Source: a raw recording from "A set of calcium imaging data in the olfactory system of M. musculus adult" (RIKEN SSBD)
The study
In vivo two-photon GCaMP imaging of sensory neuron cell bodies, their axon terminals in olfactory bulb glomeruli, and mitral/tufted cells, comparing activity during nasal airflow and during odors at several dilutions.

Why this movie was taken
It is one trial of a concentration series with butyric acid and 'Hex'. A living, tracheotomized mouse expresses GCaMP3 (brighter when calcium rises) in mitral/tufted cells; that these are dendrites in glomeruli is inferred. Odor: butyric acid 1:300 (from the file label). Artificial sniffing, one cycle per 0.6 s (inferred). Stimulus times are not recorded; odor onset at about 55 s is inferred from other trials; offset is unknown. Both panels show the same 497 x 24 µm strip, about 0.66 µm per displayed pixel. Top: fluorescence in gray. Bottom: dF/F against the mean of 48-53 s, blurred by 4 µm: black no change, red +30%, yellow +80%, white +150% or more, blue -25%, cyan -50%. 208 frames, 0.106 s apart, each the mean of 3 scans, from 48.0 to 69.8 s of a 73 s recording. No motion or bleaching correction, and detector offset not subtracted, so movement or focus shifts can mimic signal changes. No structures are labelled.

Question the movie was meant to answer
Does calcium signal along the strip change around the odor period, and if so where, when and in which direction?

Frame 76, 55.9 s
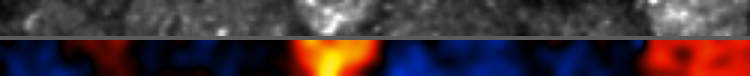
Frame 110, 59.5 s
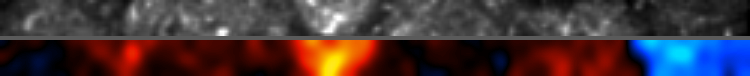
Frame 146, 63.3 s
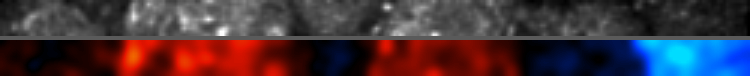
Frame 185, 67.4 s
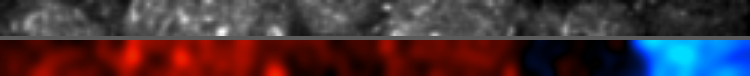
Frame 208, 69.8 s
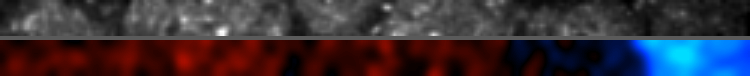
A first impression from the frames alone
One glomerulus goes from odor excitation to a pulse-free silence that outlasts its neighbours' responses. Seen: these tufts rise first, at about 55.0 s, to nearly +50%. They lose their 0.6 s pulse while still high, fall smoothly through baseline at about 56.5 s, and sit at -34 to -39% to the end while neighbours keep cycling. The pulse is lost before the mean falls, and the level creeps slightly deeper after the likely odor end. Known: very strong drive can push sensory neurons into depolarization block or adaptation. Inference: the most sensitive sensory neurons are overdriven, so the glomerulus becomes a lasting 'off' channel that even airflow cannot drive. Sustained presynaptic or periglomerular inhibition would look similar. The 1:2700 trial repeats the silence and 'Hex' does not, which argues for odor specificity.

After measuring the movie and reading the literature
A smell silences one input channel for seconds
In one mouse, in 2 of 2 butyric acid trials and 0 of 3 trials of another odor, one smell-processing unit switched on for about a second and then went dark and stopped responding to artificial sniffs until the movie ended, about 8 s after the odor seems to have stopped, while its neighbours kept pulsing.

What would decide the cause is missing: no sensory terminals, blockers, low dose or recovery were recorded. What is seen is one glomerulus in one mouse, silent in 2 of 2 butyric acid trials and 0 of 3 'Hex' trials.

Before the odor this glomerulus brightens and dims with each 0.6 s artificial sniff, by 22-23% of its resting fluorescence in gray-panel units. At about 55 s, when butyric acid probably arrives, it rises one frame before the other excited glomerulus, peaks within half a second, and never shows a second sniff peak. By 58 s it is far below even the lowest troughs seen before odor, and it stays there. About 1% of the pulse remains after 64 s, not distinguishable from shuffled data, and 3% would almost always have been detected. Five neighbouring regions keep 90% or more of theirs. With 'Hex' the same glomerulus gives pulsed excitation and goes on pulsing.

Frame averaging, movement, clipping and bleaching do not explain this: the same frames show pulses next door, the image shifts by 0.4 um at most, its structure persists, and pixels are not clipped. The gray scale's unknown black level makes percentages approximate. A trace of pulse during odor in the 1:300 trial (0.58%, p 0.016) is not in the 1:2700 trial.

Two parts of the first reading need adjusting. The signal is high without pulses for about a second, but its decay (0.5-0.6 s) is close to a neighbour's after odor (0.45 s), so firing may have stopped within about one sniff. The late deepening is a step near odor end, partly because a few dendrites stay lit until then; weak pulses in them cannot be excluded.

Failure of sensory input after very strong drive is the best account, at about even odds. It explains loss of both odor and airflow responses. Against it, a ninefold dilution changed nothing, so overdrive is inferred. And a neighbour excited by 'Hex' stays suppressed afterwards with about half its pulse, in 3 of 3 trials: lasting suppression is not unique to this glomerulus, and the silence may be the extreme of a graded process. Inhibition in the bulb is therefore a serious rival. Whether these are the most sensitive neurons is untested.

The nearest paper opened, PMC8059884, reports input that adapts strongly at higher concentration and rare excitation-then-suppression. What seems left is the near-complete loss of airflow response for about 8 s after odor. The source paper and Lecoq 2009 were not readable, so novelty is provisional. Imaging sensory terminals here until recovery would settle it.

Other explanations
1. Sustained inhibition at or after the first synapse (GABA-B/D2 on terminals, periglomerular or short-axon cells): about 33%. For: inhibition cuts pulses here during butyric acid (D 14% to about 5%, A 9% to 3-4%), and D after 'Hex' shows suppression and halved pulses lasting to the end of 3 of 3 movies, so lasting post-odor suppression does occur in this strip (its own cause is unknown). Against: none of these loses the pulse entirely; the lowest kept fraction after 64 s is 0.48, against 0.01 in X. PMC8059884 found overt mitral/tufted suppression often accompanied by reduced glutamate input.
2. Failure in mitral/tufted cells themselves or transmitter depletion: about 10%. For: a few dendrites stay lit without a detectable pulse during odor. Against: depolarized dendrites would be expected to keep calcium high, while most neuropil sinks far below the normal trough.
3. Late receptor inhibition by a slowly clearing ligand: about 5%. Does not by itself give the initial excitation.
4. Movement, focus, bleaching, clipping or averaging: about 2%. Shifts at most 0.4 um, internal image kept at r 0.89-0.93, zero pixels below 0.03%, same odor repeats it, other odor does not.

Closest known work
Nearest opened: PMC8059884 (passages). Same: pulsed glutamate input onto mitral/tufted dendrites becomes highly adapting at higher concentration in some glomeruli; biphasic excitation-suppression in 26 of 748 responsive pairs; overt suppression often tracks reduced input. Left as new: loss of about 99% of the airflow pulse for seconds after the odor, in one glomerulus.
PMC6666444 (Lecoq, Tiret, Charpak 2009, 'Peripheral adaptation codes for high odor concentration in glomeruli'): tried, not in the open collection; known from title, citations and recall. As recalled, high concentrations give fast-adapting glomerular responses through reduced nerve-terminal input. Probably closer still; could contain the post-odor silence.
PMC6045664: opened by passages. Proposes Na+ channel inactivation limiting spikes at high concentration; no lasting single-glomerulus silence in the passages read.
PMC11908152 (preprint): opened by passages. Sensitive mitral/tufted glomeruli shrink at high concentration; says this is not rapid adaptation and models it as inhibition.
PMC4585128: opened by passages. Peripheral habituation after 30 s odor, recovery over minutes.
PMC5890244: opened by passages. Strongest ligand of one receptor evokes an early stereotyped burst in sister cells, then diverging responses.
PMC13116878: opened by passages. Airflow and sensory neuron firing set basal glomerular calcium, which fits the drop below baseline.
PMC7335155: opened by passages. Antagonism in mixtures, different.

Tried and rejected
Movement or focus loss: registration and image correlation. Clipping: zero-pixel fraction. Missed weak pulses: shuffle and injection tests, pixelwise test. Pulse moved to another frequency: broad scan. Frame averaging: the same 0.106 s frames show the pulse in this glomerulus before odor and in its neighbours during the silence. Bleaching: starts at odor onset in one region, and pulsing is present before odor in all movies. Global loss of airflow: neighbours pulse. Slow deepening of silence: flat after odor.
Withdrawn from my first version: that suppressed neighbours always recover at once. That holds for A and D after butyric acid, but D after 'Hex' stays suppressed with half its pulse in 3 of 3 trials.
Left open: X's baseline is lower relative to neighbours in 'Hex' files (0.21-0.24 against 0.27-0.29); trial order and focus unknown.

